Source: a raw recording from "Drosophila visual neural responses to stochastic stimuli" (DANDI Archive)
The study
The authors image neurons of the motion-detection circuit in the optic lobe of living fruit flies by two-photon microscopy while the flies view visual stimuli. They alter ion channel expression in single cell types to ask how the timing of inputs to the direction-selective T4 and T5 cells relates to the speed tuning of motion detection.

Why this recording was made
It is one of many in the collection, not chosen for what it shows and possibly uneventful. It is from a female control fly with no manipulation listed (Mi1_ArcLD); other flies express the sodium channel NaChBac in Mi1. One grey panel shows fluorescence of ArcLight, a voltage indicator that dims slightly on depolarisation, in Mi1 neurons (excitatory medulla inputs to T4). The stimulus during the clip is not stored. The clip is an excerpt, 0 to 59.69 s, 195 frames, each averaging 4 raw frames (about 0.31 s; 13 Hz raw rate assumed), so fast signals are blurred and voltage changes may be too small to see. Contrast is fixed, with 1 px smoothing; scale unknown. Stored frames appear already motion-corrected: black margins and jumps can be artefacts, and 12 raw frames were moved back. Horizontal stripes or uniform flicker are probably stray stimulus light.

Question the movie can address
Does ArcLight fluorescence in control Mi1 neurons change over the minute, where and when, and can any change be told apart from movement, stray light or noise?

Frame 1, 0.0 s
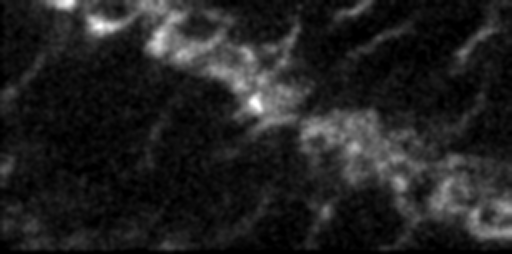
Mi1 neurons are columnar cells of the medulla, roughly one per point in visual space, each sending a single neurite down through the layers and branching mainly in M1, M5 and M9/10. In other work, L1 releases glutamate, which can inhibit its targets through the chloride channel GluClα. Brightening quiets L1, and Mi1 depolarises, then passes a cholinergic ON signal to T4 dendrites in M10. This sign change is not made at one synapse alone: Mi1 loses its ON responses when GluClα is lost throughout the brain but keeps them when only Mi1 lacks it, and GABA receptors also contribute [PMC6845231]. The time course of Mi1 voltage is one of the delays T4 compares across neighbouring columns, which is why the study alters Mi1 channels with NaChBac. This control fly shows the unaltered membrane.

Here the Mi1 arbors of neighbouring columns merge into one oblique, knotted band, probably a single synaptic layer, though the frame does not identify which. Thin neurites lie in the darker neuropil on either side, as expected of processes running between layers. ArcLight sits in the plasma membrane, so the hollow loops along the band are probably membrane outlining thick processes or arbors wrapping unlabelled partners. Brightness differs between arbors, but this reflects expression, membrane density and focus as much as voltage. One frame therefore gives only a baseline: depolarisation would have to appear later as slight dimming of arbors that stay in place.

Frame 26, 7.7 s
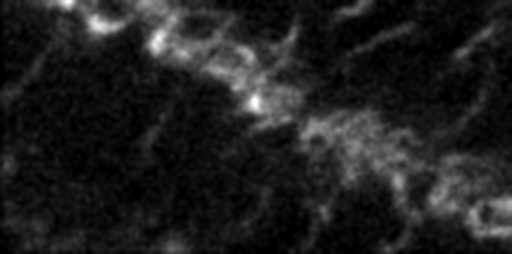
The Mi1 arbors stay in place for these 8 s while their brightness rises and falls together, without a change that can be assigned to voltage. The whole band is about 10% brighter than its typical level at 1.5 to 2.5 s, about 12% dimmer at 5.8 s, and back within one 0.31 s step. All columns change alike, and the dim neuropil changes by a similar fraction at the same moments. Added stray light would give bright and dark tissue the same absolute amount, so it cannot be the main cause. A shared change in laser power or detector gain is likelier, because such a swing is large for ArcLight, but a voltage change common to all Mi1 cells would also dim scattered Mi1 light in the neuropil and cannot be excluded without the stimulus record.

The brightest spot, the hollow loops and the gap between neighbouring arbors persist, which favours dense or heavily labelled membrane at that spot. The thin neurites lengthen, break up and reappear without a consistent trend, as expected when small depth shifts and photon noise act on a process that thin.

In other work Mi1 responses are graded and last a fraction of a second, so averaging over 0.31 s could hide them.

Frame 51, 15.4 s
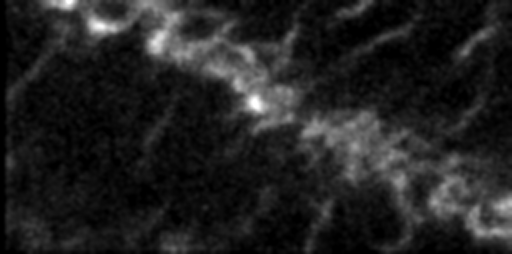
The Mi1 arbors again show no sustained dimming, so there is no sign of a lasting depolarisation or of obvious loss of indicator over these 8 s. Their brightness still dips briefly, by roughly 7 to 11% near 8.9, 11.7 and 13.5 s, and each dip is shared by every column and by the dim neuropil. The last ends within one 0.31 s step. Changes this uniform fit fluctuating excitation or detection, or a voltage change common to all Mi1 cells, better than a response in some columns.

The arbors at the far end of the band vary most in form. One shifts between a diffuse mesh and a clearer ring, while the brightest spot and the gap between neighbouring arbors are unchanged. Mi1 arbors are small, so a voltage change would probably spread through a whole arbor and dim its membrane fairly evenly. Here parts of an arbor fade while others hold or sharpen, which fits slightly different depths of a folded membrane passing through focus. The brain was probably moving too: a narrow dark margin opens along one edge, as expected when registration corrects a sideways shift, though such correction cannot undo movement in depth. Brief graded responses could still be hidden.

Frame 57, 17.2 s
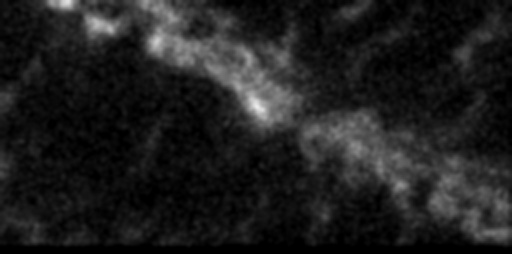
Here the brain itself probably moves, and the Mi1 neurons show no voltage response that can be separated from it. Up to 16.9 s the arbors keep their form while a dark margin slowly widens along one edge, consistent with slow drift being corrected. Then, within one 0.31 s step, the whole band loses detail: the brightest spot smears along the band, the far hollow loop loses most of its outline, and the thin neurites fade.

This partly mimics depolarisation, because ArcLight would also dim. But voltage should lower brightness and leave membrane shape intact, whereas here the mesh blurs, and membrane beside the brightest spot looks brighter as the spot itself spreads. Tissue shifting in depth, or moving during the averaged raw frames, explains this better. The cause is unseen; in other tethered flies, muscle contractions or leg movements can displace the brain. Whether the arbors regain their earlier form will test this.

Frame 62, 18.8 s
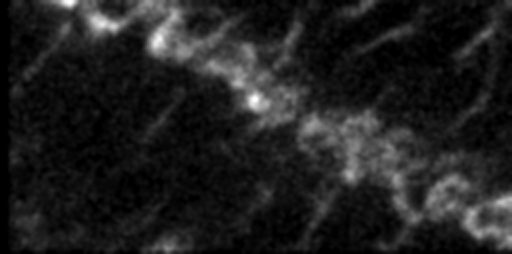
The Mi1 arbors regain crisp membrane outlines within about 1.5 s, so the loss of detail at 17.2 s was probably brain movement rather than a voltage response. Recovery comes in two stages. The arbors stay smeared at 17.5 s, then by 17.8 s the brightest spot is compact again and the mesh beside it resolves into separate knots, as expected if rapid motion during averaging has stopped.

The far arbors, however, remain a diffuse mesh until about 18.5 s, when a ring and the hollow loop emerge. By 18.8 s both are more complete than they were just before the disturbance, an arm joins the neighbouring arbor, and the brightest spot is somewhat weaker relative to its surroundings. The brain has therefore probably not returned to its earlier plane but passed through it to another depth. The dark margin supports this: it leaves the lower edge, where it was widest at 18.2 s, and opens along a side edge instead, so the direction of displacement has changed.

Voltage cannot redraw membrane shape like this. Any ArcLight signal during these seconds is confounded, because different membrane is being sampled.

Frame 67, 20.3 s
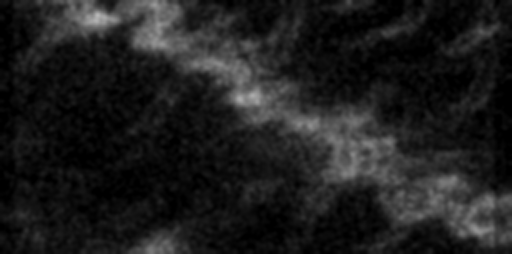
The brain is still sliding away from its earlier position, carrying the Mi1 arbors through further depths from 18.8 to 20.0 s. The membrane stays sharp, but the far ring opens wider, the arm beside it strengthens, and the brightest spot loses roughly a fifth of its brightness relative to its surroundings. The dark side margin widens from about 8 to 13 px, or 2 to 3% of the field width, before levelling off. This is a continuing displacement rather than a return to the early plane, so the weaker spot cannot be read as depolarisation.

By 20.3 s the arbors and thin neurites look smeared or doubled sideways, but this need not be a new jump of the brain. Both side edges carry a strip at much reduced brightness, as expected if the averaged raw frames were placed at two positions about 18 px apart. Some raw frames with large shifts were moved back when the clip was prepared, which would produce just this mixture. The dimmer, drawn-out spot and the lost ring then follow from overlaying two placements of the same membrane, while any voltage change in this frame is unreadable.

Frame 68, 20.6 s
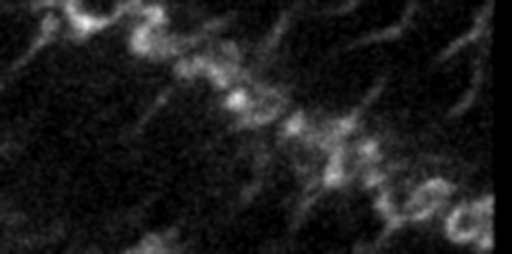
The Mi1 arbors are sharp again within one 0.31 s step, but displaced sideways as a whole by about 18 px, or 3.5% of the field width. A black strip of nearly the same width fills the opposite edge, and the earlier side margin has gone. The simplest reading is that these raw frames are among those whose large registration shift was undone, so the tissue now appears where it was actually scanned. The apparent jump is therefore mainly one of placement, and the smear at 20.3 s was its transition.

Beneath this, the brain continues its slower excursion. The side margin showed a displacement of about 12 px at 20.0 s, and the uncorrected position now shows about 18 px. The far arbors keep their separate ring and hollow loop, the arm beside them is continuous, and the brightest spot remains weak, so the membrane section closely matches that at 20.0 s.

The same structures on both sides of the smeared frame rule out remodelling and give no evidence of a second abrupt disturbance. The spot's low brightness belongs to this displaced depth and is not a readable electrical response.

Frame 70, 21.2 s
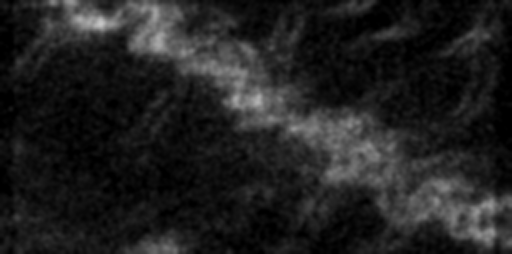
The Mi1 neurites have not moved abruptly again; they are recorded twice in one averaged frame. At 20.9 s the arbors are sharp, the far ring opens into a clear round outline, and the whole picture is still offset by about 19 px with a matching black strip at one side. This is the furthest point of the brain's sideways displacement so far.

By 21.2 s several thin neurites on both sides of the band appear as faint parallel pairs, the brightest spot splits into two side-by-side lobes, and the ring and hollow loop overlap into mesh. Both side edges again carry a partly dark strip. Neurites cannot duplicate in 0.31 s, and the pairs are spaced by about 20 px, close to the placement offset. They are most simply the same processes overlaid at two placements, some raw frames moved back and others left corrected.

Spreading each membrane's light over two places lowers peak brightness, so the dim spot is not evidence of depolarisation. Mi1 voltage cannot be read here, but neither does this blur show that the fly moved at 21.2 s.

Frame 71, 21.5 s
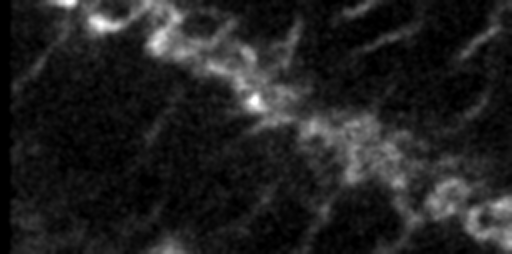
The Mi1 membrane returns to single, sharp outlines within one 0.31 s step, which supports the reading that the paired neurites at 21.2 s were the same processes recorded at two placements. The pairs on both sides of the band each collapse to one thin line, the brightest spot becomes one compact spot, and the far ring and hollow loop reappear together. The picture is back in its corrected position, with a side margin of about 9 px.

That margin was about 12 px at 20.0 s, and the uncorrected offset reached about 19 px at 20.9 s, so the brain has probably passed its furthest displacement and begun to return. The membrane agrees: the ring and arm are less open than at 20.9 s, and the spot is brighter relative to its surroundings. The two smeared frames were changes of placement laid over one smooth excursion that began after the disturbance at 17.2 s.

Repolarisation could brighten ArcLight, but it would not merge two lobes or join paired neurites. Because depth is still changing, the recovery of the spot cannot be assigned to voltage. The cause of the excursion is unseen, though movement by the fly is plausible.

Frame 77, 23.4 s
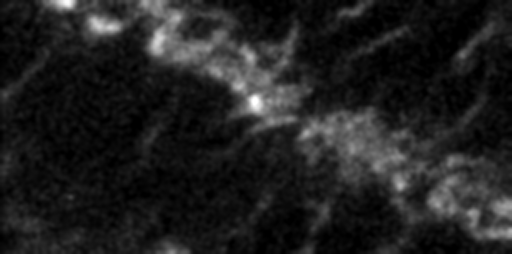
The brain is settling out of its sideways excursion, carrying the Mi1 arbors back toward the section seen in the first 17 s. The dark side margin narrows steadily and closes by about 23.1 s. Over the same interval the far ring loses its closed outline from about 22.5 s, partly regains it at 23.1 s, then gives way to a rounded knot with faint mesh beside it, much as before the first disturbance. At the opposite end of the band, a curved arbor loses its connecting arm and shrinks to a short, bright piece.

The brightest spot stays compact and the thin neurites stay single, so mixing of two placements cannot explain this. Depolarisation might dim these arbors but would not exchange one membrane outline for another. The joint recovery of position and membrane pattern instead points to one reversible movement.

Brightness also rises to about 10% above its typical level at 22.2 to 22.5 s and falls again by 23.1 s. The band and the dim neuropil rise together, so the change is field-wide; shared illumination, detection, or a voltage change common to all Mi1 cells could produce it, and no column stands out.

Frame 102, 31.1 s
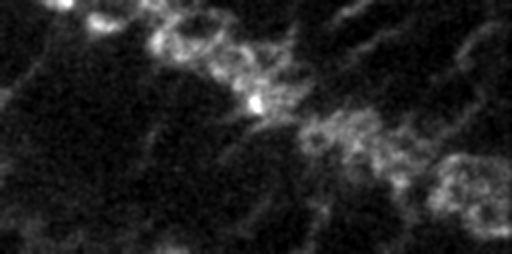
The brain has probably settled into a steadier position, slowly bringing a slightly different section of the Mi1 arbors into focus. No abrupt smearing or paired neurites stand out, although a very brief jump could be missed. The thin process below the brightest spot weakens by 24.6 s, while the far arbor goes from a knot with loose mesh to a large rounded outline by about 26 to 27 s. At the opposite end of the band, the hollow loop gains a more complete lower rim, clearest from 28.6 s. The thin process partly returns at 28.6 s while the far arbor stays rounded, so these features can move separately, perhaps through slight tilt.

The dip at 25.8 to 26.5 s is not focus. The whole band dims by about 10%, the dim neuropil falls by slightly more, and the brightest spot holds up relative to its surroundings while outlines stay much the same. By 29.5 s band and neuropil are both about 11% above their typical level. A field-wide change in excitation or detection fits best; a voltage change shared by all Mi1 cells could also do it, and the missing stimulus record leaves this open. No lasting dimming suggests marked bleaching.

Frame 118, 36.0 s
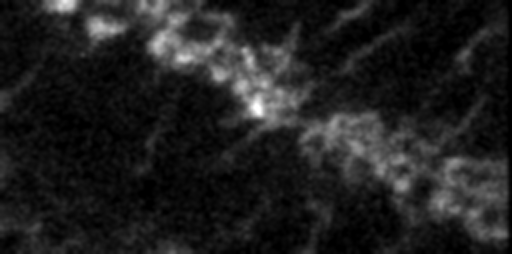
The Mi1 arbors hold nearly still for about 4 s, and no column departs from the others in a way that suggests a voltage response. From 31.1 to 35.1 s the brightest spot, the hollow loop and the gap between neighbouring arbors all persist, and the thin neurites stay single, so this is among the steadiest stretches since the movement near 17 to 23 s. A very narrow dark margin along one edge from 33.8 s suggests slight sideways drift, which registration largely corrects.

At 35.4 s the whole band then dims by about 11% in one 0.31 s step and only partly recovers by 36.0 s. The dim neuropil falls by a similar fraction, and the membrane pattern is not redrawn, so depth is an unlikely cause. The brightest spot keeps or slightly gains prominence relative to its surroundings, and the knots beside it separate a little more clearly at 36.0 s, which may be small focus change or noise. A uniform drop is what shared depolarisation would give, but it is also what a fall in laser power or detector gain would give, and dimming of the neuropil with the arbors cannot tell them apart. Fast graded responses could still be hidden by the averaging.

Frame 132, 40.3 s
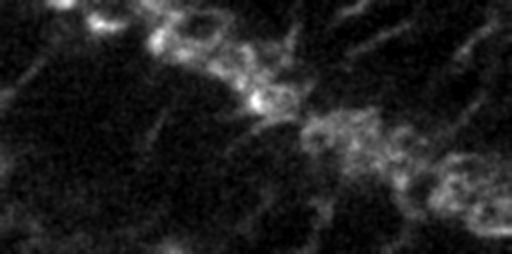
The brain stays close to the same depth until 40.0 s, then shifts slightly by 40.3 s, and no voltage response can be separated from this. Through most of the interval the Mi1 arbors hold their form and remain at the lower brightness reached after 35.4 s, with the band varying by only about 4% either way. The brightest spot keeps its prominence, and the narrow side margin closes by about 38 s as a slight drift is undone.

At 40.3 s several outlines change together. The bright strip along the far arbor's lower rim, already visible but weaker in the preceding seconds, stands out more; a knot in the neighbouring arbor weakens and a faint arm below it emerges. At the opposite end a short piece of membrane sharpens into a bright crescent, and the bright area of the main spot shrinks a little. Hyperpolarisation would brighten ArcLight, but probably not just one rim of a small, connected arbor while another part fades. The whole pattern steps toward the section seen during the earlier sideways excursion, though much less far. The thin neurites stay single, so this is a small change of view rather than smearing or remodelling.

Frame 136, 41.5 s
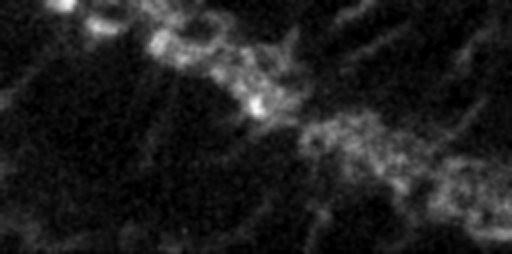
The brain probably returns from the small shift that began at 40.3 s, bringing the Mi1 arbors back near their preceding section by about 41.5 s. At 40.6 s the changed view persists: the brightest spot covers a smaller area and is slightly less prominent. From 40.9 s the overall membrane pattern moves back, and by 41.5 s the spot has regained its prominence and much of its area.

Finer parts follow this change. The thin process below the spot is distinct at 40.3 s, shortens by 40.6 s and is only a faint trace from 40.9 s, while the small ring of membrane beside the spot gives way to loose knots. By 41.5 s the hollow loop has a less complete outline and the crescent at that end of the band is broader and dimmer, which could also reflect slight movement during averaging. Most thin neurites remain single, so two widely separated placements are unlikely.

Depolarisation should dim connected membrane together. Here the spot recovers while neighbouring fine processes fade, which fits focus better. The far arbor's lower rim varies from frame to frame and does not mark a lasting electrical change.

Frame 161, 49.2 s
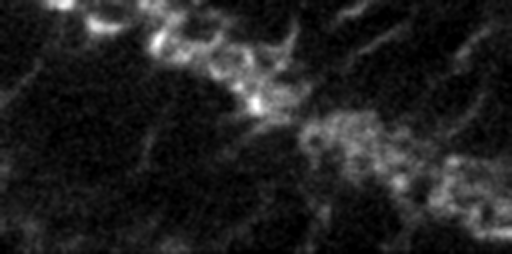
The Mi1 arbors stay in place for nearly 8 s, and their fine membrane comes in and out of sharper view without a dimming that lasts. The thin process below the brightest spot is visible again by 42.8 s, and its clarity then varies. Between the spot and the hollow loop, loose knots resolve into a small ring from about 46.8 s, clearest at 49.2 s, when a thin spur nearby and the crescent at that end of the band are also crisp. The far arbor's lower rim weakens near 42 s and is stronger again from about 46 s, so it too varies with the section viewed. Small returns in depth, or less movement within each average, explain these partial changes better than voltage, which would not reopen the dark centre of a ring.

Overall brightness behaves differently. The band is about 9% above its typical level at 42.8 s, falls back within about 1.5 s, and makes steps of 8 to 13% between 47 and 49 s. The dim neuropil follows closely each time, so no single arbor is responding alone. Shared excitation or detection changes are the likeliest cause, although a voltage change common to all columns cannot be excluded. Brief graded responses remain unresolved.

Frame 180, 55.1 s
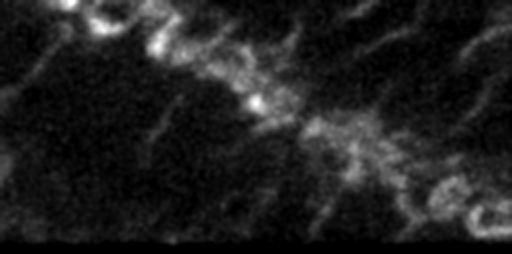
The brain moves first one way and then abruptly another, changing the section of the Mi1 arbors in focus. Until 54.2 s the arbors hold their places with no sustained dimming; fine parts such as the small ring loosen, and brief brightness steps of 12 to 13% near 49.5 to 50.5 s are shared with the dim neuropil.

A dark margin then opens along the lower edge, reaching about 11 px at 54.8 s. In that frame detail softens and the far arbor spreads into a diffuse mesh, much as at 17.5 s. One 0.31 s step later, at 55.1 s, the mesh has given way to a compact rounded knot beside a separate, open-centred outline. The neighbouring arbor loses its bright knot and shows an arm bending below it, while at the opposite end the crescent extends into a cup. Several thin neurites are longer and sharp, the tail of the process below the brightest spot fades, and the spot itself is less prominent.

Outlines are crisp and neurites single at 55.1 s, so this is not the doubling of 21.2 s. Voltage could not reveal new membrane, and growth would be too fast. The repeated sequence, diffuse mesh and then a crisp different section, suggests the same kind of brain movement, probably from the fly. Brightness before and after cannot be compared as voltage.

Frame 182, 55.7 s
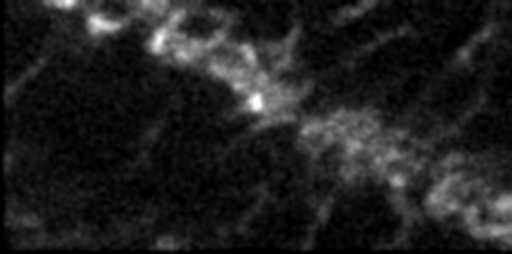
The brain probably slides back in depth, undoing much of the shift seen at 55.1 s and carrying the Mi1 arbors partly toward their earlier plane. At 55.4 s the compact far knot and the open-centred outline beside it are still present. By 55.7 s the knot has loosened into mesh, the neighbouring outline is less crisp, and the cup at the opposite end has shrunk to a short bright piece. Close to that piece, the hollow loop regains a closed rim around a dark centre.

The brightest spot becomes tighter and brighter while a knot hanging from the next arbor fades. Neighbouring Mi1 cells could differ in voltage, since each views its own point in space, but voltage would not close a loop in one arbor and dissolve a knot in another. Thin neurites weaken yet stay single, so focus explains this better than sideways blending. The shifting dark margins also indicate sideways movement, so no depolarisation or hyperpolarisation can be isolated.

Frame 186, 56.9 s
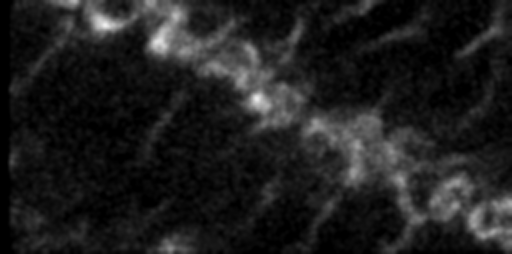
The brain probably drifts in depth again, carrying the Mi1 arbors back to much the same section seen at 55.1 s, so the return at 55.7 s was only brief. This shift is gradual, taking about 1.2 s. By 56.6 s the far mesh is resolving into a compact knot beside an open-centred outline. By 56.9 s both are crisp, the arm below the neighbouring arbor is continuous, and the crescent at the opposite end has again extended into a cup while the hollow loop loses its closed rim.

The brightest spot dims and broadens from 56.3 s, which alone could resemble depolarisation. However, it was tight and bright when the other outlines were at 55.7 s, and fades as the 55.1 s outlines return, so its brightness probably follows depth here. The thin neurites sharpen and stay single, arguing against sideways blending. The same membrane features reappearing supports reversible movement, not remodelling, and leaves voltage unreadable.

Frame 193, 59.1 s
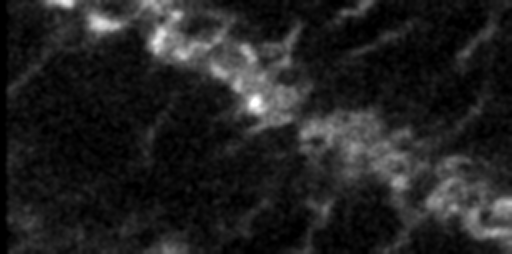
The brain probably carries the Mi1 arbors back toward the section seen at 55.7 s, slowly at first and then more quickly in the last 0.31 s. The cup at one end of the band has already shrunk toward a short bright piece by 57.8 s, while the far knot stays compact until 58.8 s. By 59.1 s that knot has loosened into mesh, the hanging knot and the arm beside it have faded, and the hollow loop has a more closed rim. The thin neurites stay single, so sideways blending is unlikely.

The brightest spot tightens and brightens by 57.8 s, before the far outlines change, so it follows them less closely than I suggested at 56.9 s; slight tilt could separate them. Hyperpolarisation could brighten ArcLight, but the membrane around the spot does not brighten with it. Near the end of the minute the spot is still strong, arguing against marked bleaching, but no Mi1 voltage change can be separated from movement.

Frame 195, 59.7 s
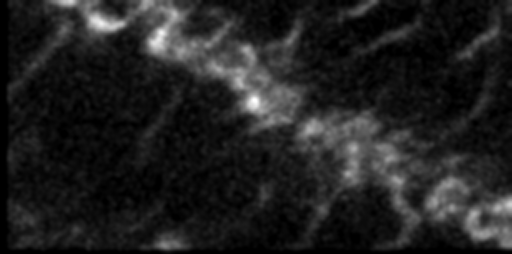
The brain probably swings back in depth, mostly within one 0.31 s step, returning the Mi1 arbors to nearly the section seen at 55.1 and 56.9 s. By 59.4 s the far mesh is already gathering into a rounded knot, and the hanging knot and the arm beside it are re-emerging. By 59.7 s the arm is continuous, the cup at the opposite end has reopened, and the thin neurites are longer, sharp and single. A dark margin along one edge suggests sideways displacement as well. The section is also very close to that at 18.8 and 21.5 s, so the brain keeps revisiting a few positions.

The brightest spot softens only slightly, whereas it dimmed clearly in this section at 56.9 s, so it is a poor guide to depth. Depolarisation could dim it, but would not restore the same outlines a third time.

Over the minute, changes in the form of Mi1 membrane come from movement, probably the fly's own. The quick rises and falls in overall brightness are a separate matter: they are shared by all columns and the dim neuropil and fit excitation or detection changes, though a common voltage change is not excluded. No sustained voltage change stands out, and fast graded responses remain untested at this averaging.

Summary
Mi1 neurons carry the ON signal down each medulla column. In other work, brightening quiets L1, and Mi1 depolarises and excites T4, so its membrane time course helps set motion timing; the sign change is shared between glutamate and GABA receptors at several synapses [PMC6845231]. Here ArcLight outlines a band of merged Mi1 arbors, probably one synaptic layer, with thin neurites on either side.

The arbors held their places until about 17 s. The brain was then displaced, blurring membrane at 17.2 to 17.5 s, and swung to another side and depth in one smooth excursion that peaked near 20.6 to 20.9 s and was over by about 23 to 24 s. The smeared frames at 20.3 and 21.2 s within it are most simply two placements of the same tissue averaged together when large registration shifts were undone, not further jumps. From 24 to 54 s the section was nearly steady, apart from a small shift at 40.3 to 40.6 s. From 54.5 s a similar sequence followed, and the brain moved back and forth until the end. The last frame resembles 18.8 and 21.5 s more than 0.0 s. Early sections did return at 23.4 s, so movement is reversible. No sustained dimming or marked bleaching stood out.

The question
The movie answers this partly. Two kinds of change can be told apart. The first changes membrane outlines, most at 17 to 23 s and 54.5 to 59.7 s and most clearly at the ends of the band. It comes with displaced margins and recurring sections, so it is movement, and voltage could not produce it. The second changes overall brightness: the band swings with a standard deviation of 4 to 5%, from about 12% below to 11% above its typical level (lowest at 5.8 s, highs at 1.8 and 29.5 s), while outlines stay the same. All columns and the dim neuropil swing together, in proportion to their brightness, so noise and added stray light cannot be the main cause. Another recording from this fly shows similar swings, and one other control fly lacks them. Laser or detector fluctuation is likeliest, but a voltage change common to all Mi1 cells cannot be excluded without the stimulus record. Remaining local differences along the band are about 2% and cannot be told from small focus changes. Fast graded responses remain untested because of the averaging, so this is not evidence that Mi1 was silent.

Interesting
First, two movement episodes, about 37 s apart, follow the same order: a displacement that softens the far arbors into mesh, then a swing to a section with a compact far arbor and open loop. The sections match closely (17.5 with 54.8 s; 20.0 with 57.2 s). This could be one repeated behaviour, such as a muscle contraction and release. I am confident of the repeat but not its cause. Filming the fly while imaging a voltage-insensitive red membrane marker would test it.

Second, the field-wide brightness swings are as large as, or larger than, the few percent expected of ArcLight, so they could hide or imitate a real response. Their being shared is clear; their origin is a guess. Recording laser power and the stimulus, and dividing by a red reference, would separate instrument from membrane.

Third, hollow loops and rings recur along the band. They may be arbors wrapping unlabelled partners or glia, or the outlines of thick processes. The shapes are reliable, though they change with depth; the wrapping is speculative. Co-labelling L1, T4 or glia, and comparison with electron-microscopy reconstructions, could identify what fills them.

